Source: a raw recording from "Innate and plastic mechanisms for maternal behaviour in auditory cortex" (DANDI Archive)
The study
Isolated mouse pups emit ultrasonic distress calls, and virgin females can come to retrieve them while co-housed with a mother and litter. The authors imaged calcium in excitatory or inhibitory auditory cortex neurons of female mice during pure tones, recorded pup calls and calls made faster or slower, asking how much call sensitivity is innate and how pup experience and oxytocin shape it.

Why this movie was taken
It is one of many recordings made to compare cortical responses across sounds and levels of experience. Mouse EV38 (C57BL/6) is a pup-experienced, co-housed virgin; left auditory cortex, in vivo. Calls with changed inter-syllable intervals were played, but sound times are not stored. The session name includes 61f and 71b, listed as prototype calls. Two-photon imaging, one grey panel: an unnamed calcium indicator in excitatory neurons, brighter as calcium rises with firing. The clip covers raw frames 66-299 of 820, at 3.9 frames/s (0.256 s apart), 0-59.14 s. A 3-frame running mean (0.8 s) and slight smoothing blur fast changes; contrast is fixed. Motion and bleaching are uncorrected; scale is not recorded; the view may be rotated or mirrored. It was not chosen for its content and may be uneventful.

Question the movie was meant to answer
Do excitatory neurons change in brightness while morphed calls are played, and if so which ones, when and how strongly?

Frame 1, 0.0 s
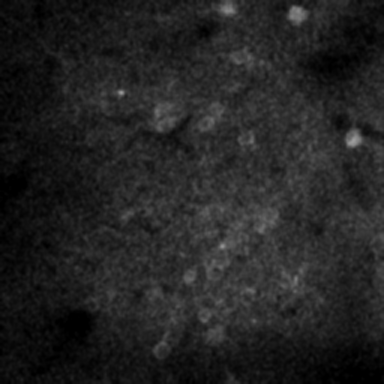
Excitatory neurons in the auditory cortex of a living, pup-experienced virgin mouse sit here in a felt of dendrites and axons, the neuropil, whose own indicator probably gives much of the diffuse glow. Several cell bodies appear as thin rings, because the indicator fills the cytoplasm and is largely kept out of the nucleus. Three brighter somata near the edges look filled in; they may be strongly expressing cells with indicator in the nucleus, or cells with high calcium, and one frame cannot separate these. Small bright points are probably neurites cut across, and the dark patches and branching gaps are probably blood vessels or their shadows.

When such a neuron spikes, voltage-gated channels admit calcium, the indicator brightens within a fraction of a second, and the signal then fades as pumps and exchangers clear the calcium. The experiment asks whether changing the gaps between pup-call syllables alters which cells fire; in other work, call responses in the left auditory cortex of virgins grow during co-housing with pups (PMC8387235).

At this moment most ring-shaped cells are only slightly brighter than the neuropil, which fits sparse, low firing typical of excitatory cortex. This is only a baseline: resting brightness also reflects expression and focus, and sound times are unknown.

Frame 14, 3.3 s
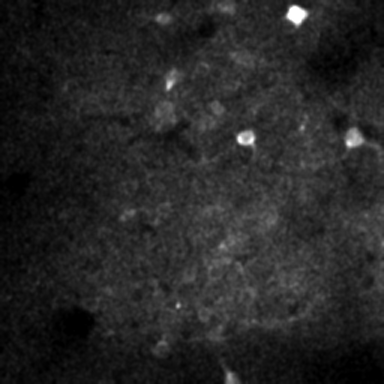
Excitatory neurons fire over these three seconds in two tight groups about a second apart. The first group rises between 1.6 and 1.9 s: the filled soma near the upper edge, which reaches the display ceiling by 2.3 s and stays there, probably through repeated spikes, an upper-edge soma, a bottom-edge soma, and a small bright spot near the lower edge, probably a neurite cut across. The second group follows at about 2.9 s, when a central ring-shaped cell, the filled soma beside the right-hand vessel and an elongated cell body near the branching gap rise within about 0.1 s of each other, with processes visible from the first two. The central ring cell had already shown a small rise at 0.5-1.0 s, shared with a neighbour.

Focus drift would not readily explain such different time courses, since quiet rings close by hold their brightness. Onsets this close suggest shared input within each group, whether from a call or from spontaneous network activity; without sound times these cannot be separated. The neuropil rises only slightly, and most cells stay quiet.

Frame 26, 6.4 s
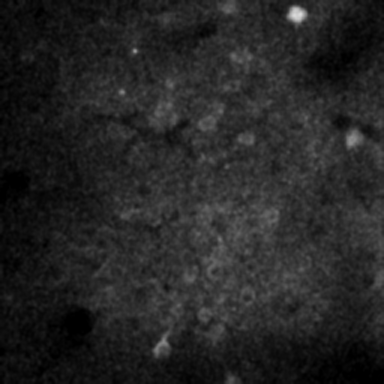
Most of the neurons that fired earlier are now clearing calcium, and a different cell begins to light up. The central ring-shaped cell fades steadily from 3.3 s and is only slightly above the neuropil by 6.4 s, without a second rise, as expected when firing slows or stops, pumps and exchangers remove calcium, and the indicator unbinds. The elongated cell fades too, nearly merging with the background by about 5 s. The upper filled soma falls below the display ceiling from about 5 s, so some of its brightness was probably calcium rather than expression alone.

A soma at the right edge brightens to a peak at 4.6 s, then weakens. A long curved fibre near the lower edge brightens to about 3.8 s and is gone by 6.4 s, probably a brief calcium transient in a dendrite. Near the lower edge, a faint ring-shaped cell brightens from 5.9 to 6.4 s together with a dendrite, probably as spikes spread back into it. Activity therefore continues to pass between scattered cells, with only a small rise in the neuropil and no evident population-wide response.

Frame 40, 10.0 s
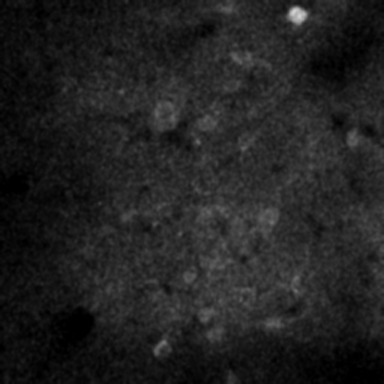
Two neighbours near the lower edge now light up in the same short window, another tight coincidence between nearby cells. Between 6.9 and 7.7 s a small ring-shaped cell brightens sharply, and a spindle-shaped body, probably a soma at the edge of the focal plane, appears with long processes from both ends. These processes follow the fibre that glowed at 3.8 s, so this is probably the spindle's second and stronger event. Calcium throughout the processes suggests that spikes spread into them. The small cell loses most of its signal by 8.7 s. The spindle's processes largely fade by 9.5 s, while its body still glows faintly at 10.0 s; thin neurites usually clear calcium faster because they have more membrane per volume.

The dendrite-bearing cell peaks around 6.7-6.9 s, dims by 8.7 s and partly recovers at 9.5 s, probably through renewed firing. The filled upper soma, which had been dimming steadily, brightens again by 10.0 s, while the soma beside the right-hand vessel goes on clearing calcium. Shared drive from a call is possible but untestable here; most other cells do not join.

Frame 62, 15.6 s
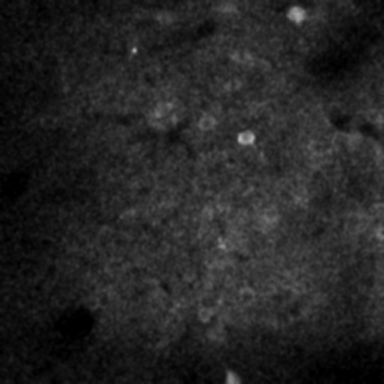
The central ring-shaped cell that fired at 3.3 s now fires again, and this time it builds up calcium in steps over several seconds. It is indistinct at 10.8 s, a faint ring by 11.8 s, then climbs through small peaks to its brightest at 15.1 s and is still bright at 15.6 s. That rise outlasts the 0.8 s averaging, so calcium probably accumulates over repeated firing rather than one brief burst. Its dark nucleus persists throughout, and nearby rings do not brighten in parallel, which argues against focus alone.

The first group from 2 s also returns together. An upper-edge soma rises at about 12.2 s, the filled upper soma and the neurite spot near the lower edge at 12.8-12.9 s, and the bottom-edge cell at 13.1 s, with a process visible; all are fading by 15 s. The repeat suggests that these cells share input, either from a call or from recurring local activity, although two occurrences could still be coincidence.

The earlier lower-edge cells, the spindle and the dendrite-bearing cell, sink towards the neuropil, as expected when firing stops. The soma beside the right-hand vessel is now steady at a low level.

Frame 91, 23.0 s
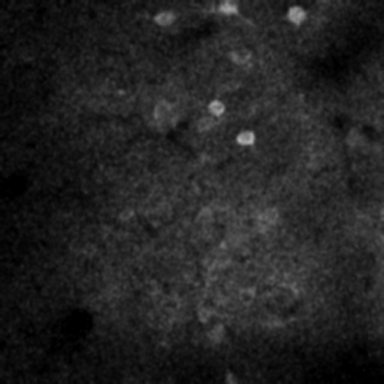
The central ring-shaped cell fires in its third bout, this time alongside a neighbour. It dims to a faint ring by 19.5 s, then rises steeply at about 21.0 s and stays bright. The neighbour just above it, which shared its small early rise near 0.8 s, lights up within 0.2 s of it, as does the spindle-shaped cell near the lower edge, whose long processes again fill with calcium but fade by 23.0 s. The process-bearing upper-edge soma is already rising at 20.5 s; another soma beside it begins to join by 23.0 s.

These cells only partly overlap with those of the 2-3 s event, as the filled upper soma and the vessel-side soma do not fire strongly, so different subsets can be recruited together. The overlap could reflect shared drive from a call or a spontaneous upswing in the local network, but most cells stay quiet. Nearby faint rings change little, so focus alone is unlikely to explain it.

Earlier, the small lower-edge ring cell that fired at 7.7 s brightens abruptly by 16.9 s, peaks at 17.4 s, then halves in about 1 s and is near its resting level after 3-4 s, as expected for a strong burst followed by calcium clearance.

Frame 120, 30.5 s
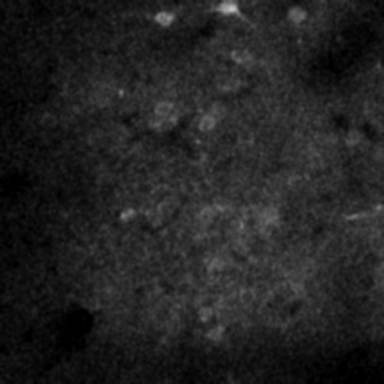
The central ring cell and its neighbour just above fire once more together and then fall silent. Both are brighter at 24.3 s than at 23.0 s, lose much of that signal by 25.6-26 s, and sink almost to neuropil level by 29.2-30.5 s. Their matching rise and decay suggests common input that stopped, followed by calcium clearance; faint rings beside them persist, so focus loss alone is unlikely.

One upper-edge soma peaks at 23.8 s, fades by 29.2 s and rebounds by 30.5 s, probably a second bout. Its process-bearing neighbour stays bright longer, dips at 29.2 s and recovers in step with it, so the two probably share drive.

Near the lower edge, the neurite spot that flashed at 2.3 and 13.3 s peaks again at 25.3 s, and the dendrite-bearing cell beside it rises more slowly to 26.6 s, its dendrite pointing at the spot. The spot may therefore lie on that dendrite. However, it leads the soma by about a second, and the same soma fired at 6.7 s with the spot dark, so it could belong to another cell. Both fade by about 28 s. At 28.4 s a branched dendrite flashes across the central rings. By 30.5 s a small left-centre soma and a right-edge neurite light up, while most cells remain quiet.

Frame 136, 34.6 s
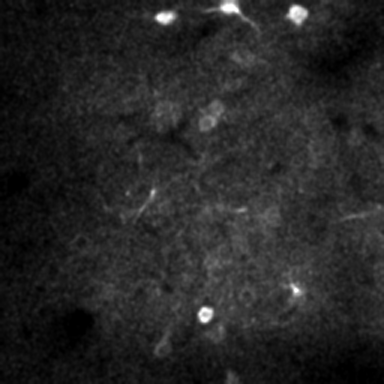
Several scattered excitatory neurons fire close together by 34.6 s, after a smaller event led by one multipolar neuron. That cell, which lies above the spindle across a dark gap and is distinct from it, appears abruptly at 32.5 s with calcium in a process. By 33.3 s its body is star-shaped and a different, long curved process shows. The processes then fade while the body still glows, as expected for faster clearance in thin neurites. A small change of focus may also alter which branches are seen.

Just before this, an upper-edge soma rises at 30.6 s, and the neurite spot and the bottom-edge cell follow at 31.4-31.6 s, so members of the early group are active again.

The upper filled soma, quiet until 33.3 s, rises at about 33.8 s and touches the display ceiling by 34.3 s. The small lower-edge ring cell jumps from faint to near-saturated within the last 0.8 s, its nucleus dark as it rises, probably through a strong spike burst. Two adjoining central cells also brighten; the upper one is the partner of the central ring cell at 21-24 s, but this time that ring cell stays silent. An upper-edge soma that peaked at 31.2 s and then dimmed rebounds.

This clustering could reflect a call or spontaneous network activity; most cells remain quiet.

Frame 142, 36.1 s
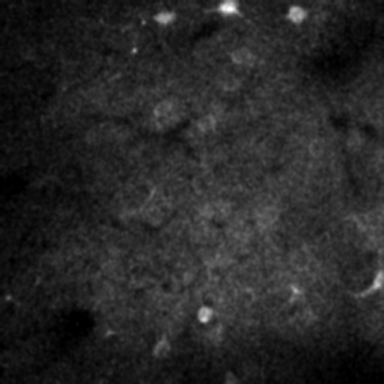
The cluster of active neurons is now winding down, while two late cells take their turn. The small lower-edge ring cell stays near the display ceiling until about 35.1 s, then dims steadily to 36.1 s, suggesting that its burst stopped within the first half second. The adjoining central cells, the multipolar body and a neurite left of centre fade over the same interval. Two of the upper-edge somata dim with them, but their process-bearing neighbour holds its peak until about 35.5 s, so firing does not stop everywhere at once.

The dendrite-bearing cell near the lower edge instead goes on filling with calcium, together with its dendrite, until about 35.5 s. The neurite spot beside it stays dark, which counts against the spot being part of that dendrite. The right-edge cell then rises at about 35.6 s and is strong by 36.1 s, with calcium also in a tapering process, so it probably fired.

The neuropil brightens by about 15% as the somata fade, mostly in the lower half of the field. Pooled input to many fine dendrites and axons may therefore outlast the somatic burst. Vessels and quiet rings keep their positions and contrast, so a large tissue movement is unlikely to explain the declines.

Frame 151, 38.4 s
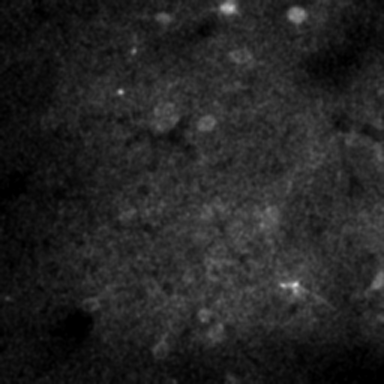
Two excitatory neurons fire one after the other while the lower-edge ring cell finishes clearing its calcium. A small ring-shaped cell beside the dark branching gap is faint at 36.9 s, brightens sharply around a dark nucleus by 37.4 s, holds until 37.9 s and then dims, as a short spike burst would produce. Its larger neighbour changes little, so focus alone is unlikely.

The multipolar cell fades almost to neuropil level by about 37 s, then rises from 37.9 s and strongly by 38.4 s, with calcium in short branches and one long, thin process. This is probably renewed firing, although its changed outline suggests that depth movement has also brought different branches into focus.

The lower-edge cell's smooth fall to a faint ring, about 3 s after leaving the ceiling, resembles its 16.9 s decay if this is the same cell. An adjacent ring does not dim, which favours calcium clearance over movement. The right-edge soma and one upper-edge soma also weaken.

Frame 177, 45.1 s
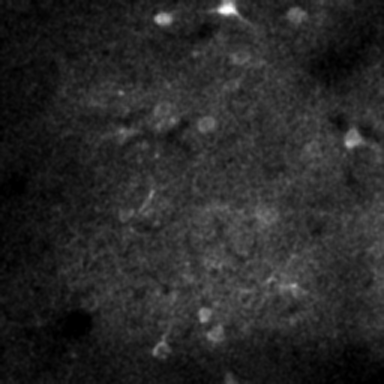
After a lull, excitatory neurons fire in a staggered wave, with different cells leading than in the 34.6 s cluster. The multipolar cell and lower right-edge soma lose most of their signal by 40.7 s. At about 41.6 s the small lower-edge ring cell rises to saturation within half a second, its dark nucleus soon hidden. The soma touching it brightens only modestly and half a second later, so a strong spike burst is more likely than a focus shift. One upper-edge soma rises within 0.1 s of it and the bottom-edge cell within 0.3 s.

The multipolar cell rebounds by 42.8 s, with calcium in a long process, then fades. By 44.0 s another upper-edge soma reaches the display ceiling, and the soma beside the right-hand vessel, silent since its 3.3 s event decayed, lights up; both show processes. The lower-edge ring cell is already clearing calcium by then, and the dendrite-bearing cell near it brightens last, by 45.1 s, as the neuropil rises by about 15%.

The filled upper soma that joined the ring cell at 34.6 s barely rises this time and dims by 44.0 s. Their pairing is therefore not fixed, perhaps because different sounds drove them or because both fire spontaneously.

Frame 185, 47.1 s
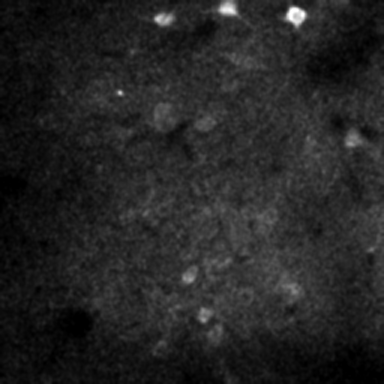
The wave is ending in most of its cells while two others start firing. The filled upper soma, which missed the last wave, changes little until 46.3 s, then rises steeply and reaches the display ceiling by 47.1 s, probably through a strong spike burst. One of its upper-edge neighbours begins to rise just behind it, at 47.1 s, while the process-bearing one stays level, so focus alone is unlikely. Its centre now looks slightly darker than its rim, so it may exclude indicator from the nucleus more than its earlier filled look suggested.

A small soma above the lower-edge ring cell emerges by 45.8 s and climbs more gradually to 47.1 s, while the ring cell itself shows a small second rise to 46.6 s and then dims.

The dendrite-bearing cell and the soma beside the right-hand vessel lose signal, as expected when firing stops and calcium is cleared. A fibre left of centre vanishes and some quiet rings lose a little contrast near 47 s, so a small focus change may add to these fades. The staggered onsets suggest no single trigger shared by all of these cells.

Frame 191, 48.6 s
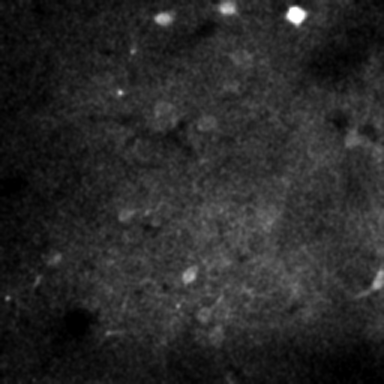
The filled upper soma keeps its calcium high while an upper-edge neighbour and then a neuron at the lower right edge join in. The upper soma's slightly darker centre also reaches the display ceiling by 47.4 s, and the cell stays there to 48.6 s, so firing probably continued past the initial burst. Saturation now hides both its peak and whether the nucleus excludes indicator. The neighbour climbs to a clear peak at 47.6 s and has lost over half of that rise by 48.6 s, a shorter burst.

The right-edge soma, indistinct until 47.6 s, appears by 48.1 s with a tapering process and is strong by 48.4 s. It probably fired, since the quiet rings and vessels keep their contrast, although a small focus change may help a soma beside the branching gap sharpen. Several lower-left neurites emerge almost together as the neuropil of the lower field brightens by nearly a fifth, so many fine processes are probably active at once even though few somata are.

A bright spot near the lower-edge ring cell rises and fades within about 1 s, probably a brief calcium transient in a neurite cut across. The ring cell dims, while the small soma above it stays bright, so firing there is probably not shared.

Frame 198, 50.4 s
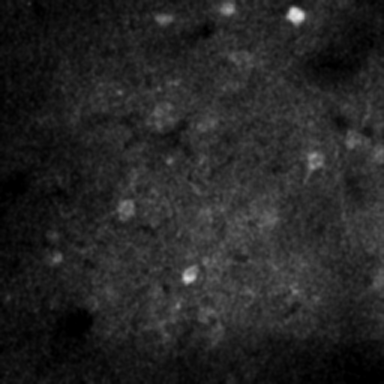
Activity passes to a neuron right of centre as the lower right-edge cell clears calcium. The new cell is indistinct until 49.7 s, emerges at 49.9 s and becomes a mottled ring with a tapering process by 50.2-50.4 s. It probably fired a short burst. It lies beyond the central ring cell, nearer the right-hand vessel, so it is not one of the pair that went quiet around 30 s.

A rounded left-centre soma brightens over the same window. It overlaps the small elongated soma that lit up near 30 s but sits slightly above it, so these are probably two adjacent cells taking turns. The surrounding quiet rings and vessels hold their contrast, which makes a shift in depth an unlikely explanation.

The neuropil reaches its highest level of the movie at 48.9 s, about a fifth above baseline, and then subsides without a matching burst in most somata. The filled upper soma falls well below the display ceiling by 50.4 s, suggesting that its firing has slowed. The small lower soma instead stays bright and gains slightly, so probably continues firing. The neurite spot near the lower-edge ring cell flashes again at 49.7-49.9 s and fades, once more without a matching rise in that cell. Most neurons remain quiet.

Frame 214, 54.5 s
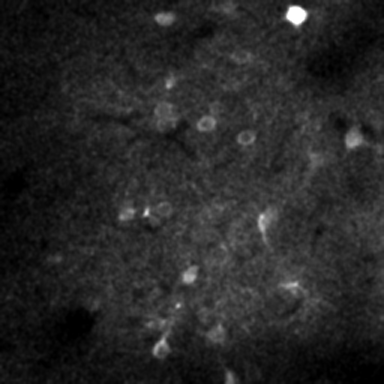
Excitatory neurons fall nearly quiet, then fire in a new cluster that builds in two steps. The cell right of centre is almost gone by 51.7 s, and the rounded left-centre soma peaks at 51.2 s and fades, consistent with short bursts followed by calcium clearance. Between 52.4 and 52.8 s the soma beside the right-hand vessel and an upper-edge soma rise, the multipolar cell lights up with a long process, and the filled upper soma, which had faded, jumps back to the display ceiling by 53.0 s. Their overlap could reflect a call or spontaneous network drive.

The second step begins at about 54 s. A curved process right of centre, the dendrite-bearing cell near the lower edge and the bottom-edge soma rise within 0.3 s of each other, and by 54.5 s the central ring cells start to brighten. Several faint rings sharpen in the same step, so a small focus change may contribute, but the largest rises are probably firing.

The neurite spot peaks at 54.0 s, just ahead of the dendrite-bearing cell whose dendrite points towards it. The two also coincided at 25-26 s, but that cell fired at 6.7 and 35.3 s with the spot dark, so they may only sometimes share input. The small lower soma declines only slowly.

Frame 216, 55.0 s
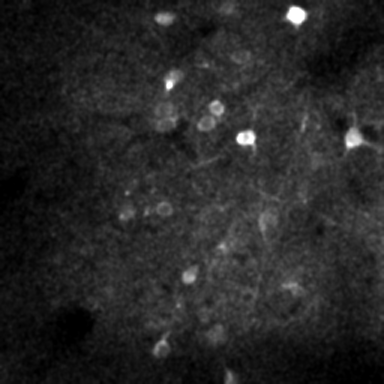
The cluster gains a third step in which the same three neurons that rose together at 2.9 s fire together again. The central ring cell, silent since about 29 s, is a faint ring at 54.5 s, bright around a dark nucleus by 54.8 s and near the display ceiling by 55.0 s, with a short process. The elongated soma above the branching gap, unseen as a bright cell since its own 3.3 s event, reappears with an intensely bright spot at one end, perhaps the base of a dendrite. The soma beside the right-hand vessel climbs further as its processes emerge. All three reach half of their rise between about 54.7 and 54.85 s, and the ring cell's partner from 21-24 s joins them.

Such a tight repeat after some 50 s suggests that these cells share a common input, although whether a call or local network activity supplied it cannot be told. The other central ring beside the partner changes far less, so focus cannot readily explain the large rises. The filled upper soma stays saturated.

The curved process right of centre, the multipolar cell and the neurite spot dim as their calcium clears. A fibre appears and another ring sharpens; these smaller changes may include a little movement in depth.

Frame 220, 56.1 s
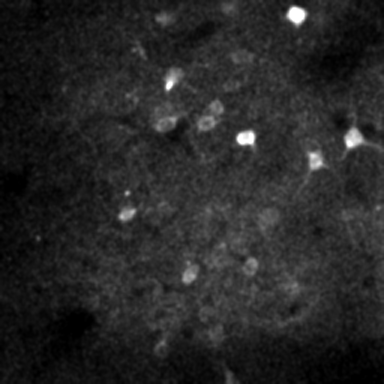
The late cluster continues to turn over rather than ending together: a multipolar neuron right of centre fires as several earlier participants fade. Barely visible at 55.0 s, it emerges by 55.3 s and is strong by 55.8 s, with calcium in a process leading from its body, then levels off. It is the same cell that fired more weakly at 50.4 s. A ring cell lower in the field brightens within about 0.1 s of it and fades again almost at once.

The elongated left-centre soma follows about half a second later, jumping between 55.6 and 56.1 s. It is the cell seen near 30 s; its rounded neighbour, which fired at 51 s, stays dim, so the two take separate turns. A ring at the branching gap also brightens by 56.1 s while the larger, paler ring overlapping it stays level, which favours firing over a change of focus.

The dendrite-bearing cell and the curved process go on dimming, as expected when firing stops and calcium is cleared.

The central ring cell saturates by 55.3 s, nucleus hidden, and stays near the ceiling, suggesting continued spiking. The elongated soma above the gap and the vessel-side soma also hold their calcium, so all three neurons that rose together remain active together. The upper filled soma remains saturated.

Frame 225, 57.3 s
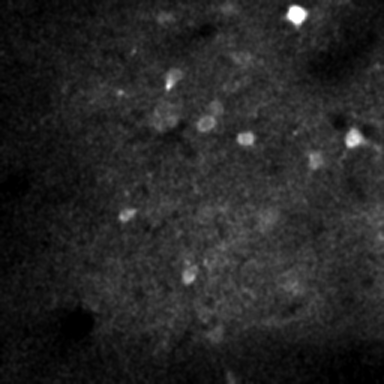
The late cluster is finally winding down: several neurons clear calcium together, and no new soma clearly starts firing. The central ring cell falls steadily from near the display ceiling to moderate brightness by 57.3 s, and its slightly darker centre shows again. The neighbouring central ring stays sharp and nearly as bright, so this fall is probably real clearance after the spike burst stopped. The multipolar neuron right of centre also fades over the same second, its process losing signal faster than its body, and the lower ring sinks back into the neuropil.

Shutdown is not shared by all. The filled upper soma's rim slips a little below saturation by about 57 s and then refills by 57.3 s, so it is probably still being driven by fresh spikes rather than merely holding old calcium. The soma beside the right-hand vessel keeps most of its signal, so it probably spiked longer or built up more calcium.

The sharp ring at the branching gap fades, leaving the broader, paler ring that overlaps it unchanged, so these are probably two cells, of which only one had fired. A small loss of contrast in other quiet rings near 56.7 s leaves room for slight movement in depth. The left-centre soma's smaller dimming is therefore ambiguous.

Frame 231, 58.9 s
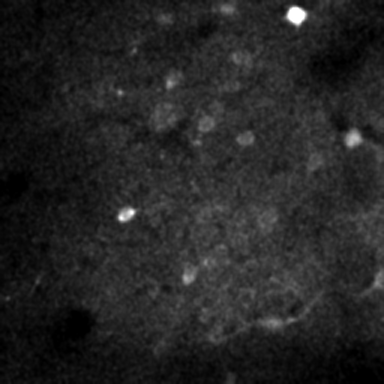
The spindle-shaped neuron fires again as most of the late cluster goes on clearing calcium. Barely visible at 57.6 s, it emerges by 57.9 s and is strongest around 58.1-58.4 s, with calcium in long processes from both ends, then dims by 58.9 s. A branched curved fibre lights up on the same schedule and arches from the spindle towards a bright point beside the small lower soma. Much of the same arch showed when the spindle fired at 7.7 s, so it is probably one of the spindle's own dendrites, filling as spikes invade it. The neurite spot that flashed repeatedly near the lower-edge ring cell stays dark, so it probably belongs to another cell.

The elongated left-centre soma, after a modest rise near 58 s, jumps by 58.9 s, probably through a fresh spike burst. The lower right-edge soma and its tapering process rise within 0.1 s of it, so the two may share drive, though they did not pair in this cluster before.

The central ring cell, the multipolar neuron right of centre, the elongated soma above the gap and the soma beside the right-hand vessel fade gradually, consistent with clearance, while the filled upper soma stays saturated. Turnover, rather than one shared response, continues.

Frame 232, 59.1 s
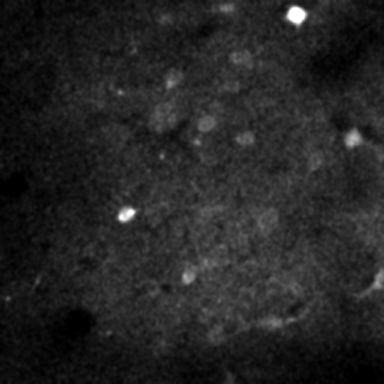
The elongated left-centre soma is still loading calcium as the clip ends, while the spindle-shaped neuron goes on clearing it. In this last quarter second the left-centre cell gains a little more, its two ends reaching the display ceiling and its darker centre shrinking, so its burst probably continued. Part of that gain may be the 0.8 s averaging catching up with the jump at 58.9 s. The lower right-edge soma, which rose with it, also gains a little and its tapering process stays visible. The spindle's long processes fade towards the neuropil faster than its body, as in its earlier events. The filled upper soma remains saturated. Most other cells barely change.

Over the minute, individual excitatory neurons did change strongly, in sparse and shifting combinations. Some combinations recurred: the central ring cell, the elongated soma above the gap and the vessel-side soma rose together at 2.9 s and again at 54.8 s. Without sound times, this movie cannot show whether altered call timing drove any of them, and saturation and small focus changes limit how well response strength can be judged.

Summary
Excitatory auditory cortex neurons admit calcium when they spike, then pump it out, so the indicator reports recent firing blurred over about a second. Over this minute activity stayed sparse and passed between scattered cells. Two groups rose at 1.6-1.9 s, led by the filled upper soma, and at 2.9 s, when a central ring cell, an elongated soma by the branching gap and a vessel-side soma fired together. The spindle and the lower-edge ring cell fired at 7.7 s. The central ring cell fired again to 15.1 s, and with a neighbour at 21-24.3 s. A looser cluster at 34.6 s wound down by 36.1 s, and a staggered wave ran from 41.6 to 45.1 s. The longest cluster began at about 52.5 s, brought the 2.9 s trio back at 54.8 s and turned over until the end, with the left-centre soma bursting last. Most other cells stayed close to neuropil brightness, but the neuropil itself rose by 13-20% several times, most at 48.9 s.

The spindle and the multipolar neuron of 32-54 s lie on opposite sides of a dark gap and are different cells. The left-centre signal comes from two adjacent somata.

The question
The movie answers this partly. Some excitatory neurons clearly changed brightness, and many cells and times can be named. The elongated left-centre soma goes from faint at 45.1 s to the display ceiling at 59.1 s. The upper filled soma goes from dim at 45.1 s to saturated at 54.5 and 59.1 s. The central ring cell has bouts at 3.3, 15.1, 21.5-24.3 and 55.3 s, the last the strongest. Strength can mostly be ranked, because saturation hides peaks. Quiet rings and vessels keep their place and most of their contrast, so large movement does not explain these events, although small focus changes may alter thin processes and faint rings.

Whether morphed calls caused any change is not answered, because sound times are missing. Onsets crowd together near 54.8 s more than chance overlap of independent cells would give, which points to shared drive. That drive could be a call or spontaneous activity. Similar neuropil swings occur in a tone session from the same mouse, so they are not specific to these calls.

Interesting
1. The filled upper soma stays at or near the display ceiling from about 53 s to the end, while most neighbours rise and fall within seconds. It probably fires in long runs: it dips slightly near 57 s and refills, and after its 34.3 s peak it lost half its signal in about 1.3 s, as quickly as its neighbours. Slow clearance is therefore less likely. I am confident of the plateau, moderately so of its cause. Cell-attached recording with unsaturated imaging would test it.

2. One group repeats while other partners change. The central ring cell, the elongated soma and the vessel-side soma rise within about 0.2 s of each other at 2.9 and 54.8 s, and the elongated soma has no other comparably strong event. By contrast, the upper soma and lower-edge ring cell brighten together at 34.6 s, but mainly the ring cell does at 41.7 s. This fits flexible ensembles with some fixed cores, or cells preferring the same sound. My confidence is high for the coincidences, low for their meaning. Repeated, time-stamped calls interleaved with silence would test it.

3. Long processes light up with several somata and usually fade sooner, as with the spindle at 58-59 s, whose arching branch also lit up at 7.7 s. Spikes probably invade dendrites, where calcium clears faster; in neocortical pyramidal cells a higher surface-to-volume ratio speeds calcium signals in thinner compartments (PMC2034355). Confidence is moderate, because small focus changes can also hide thin branches. Fast multi-plane imaging with a calcium-insensitive label would test this.

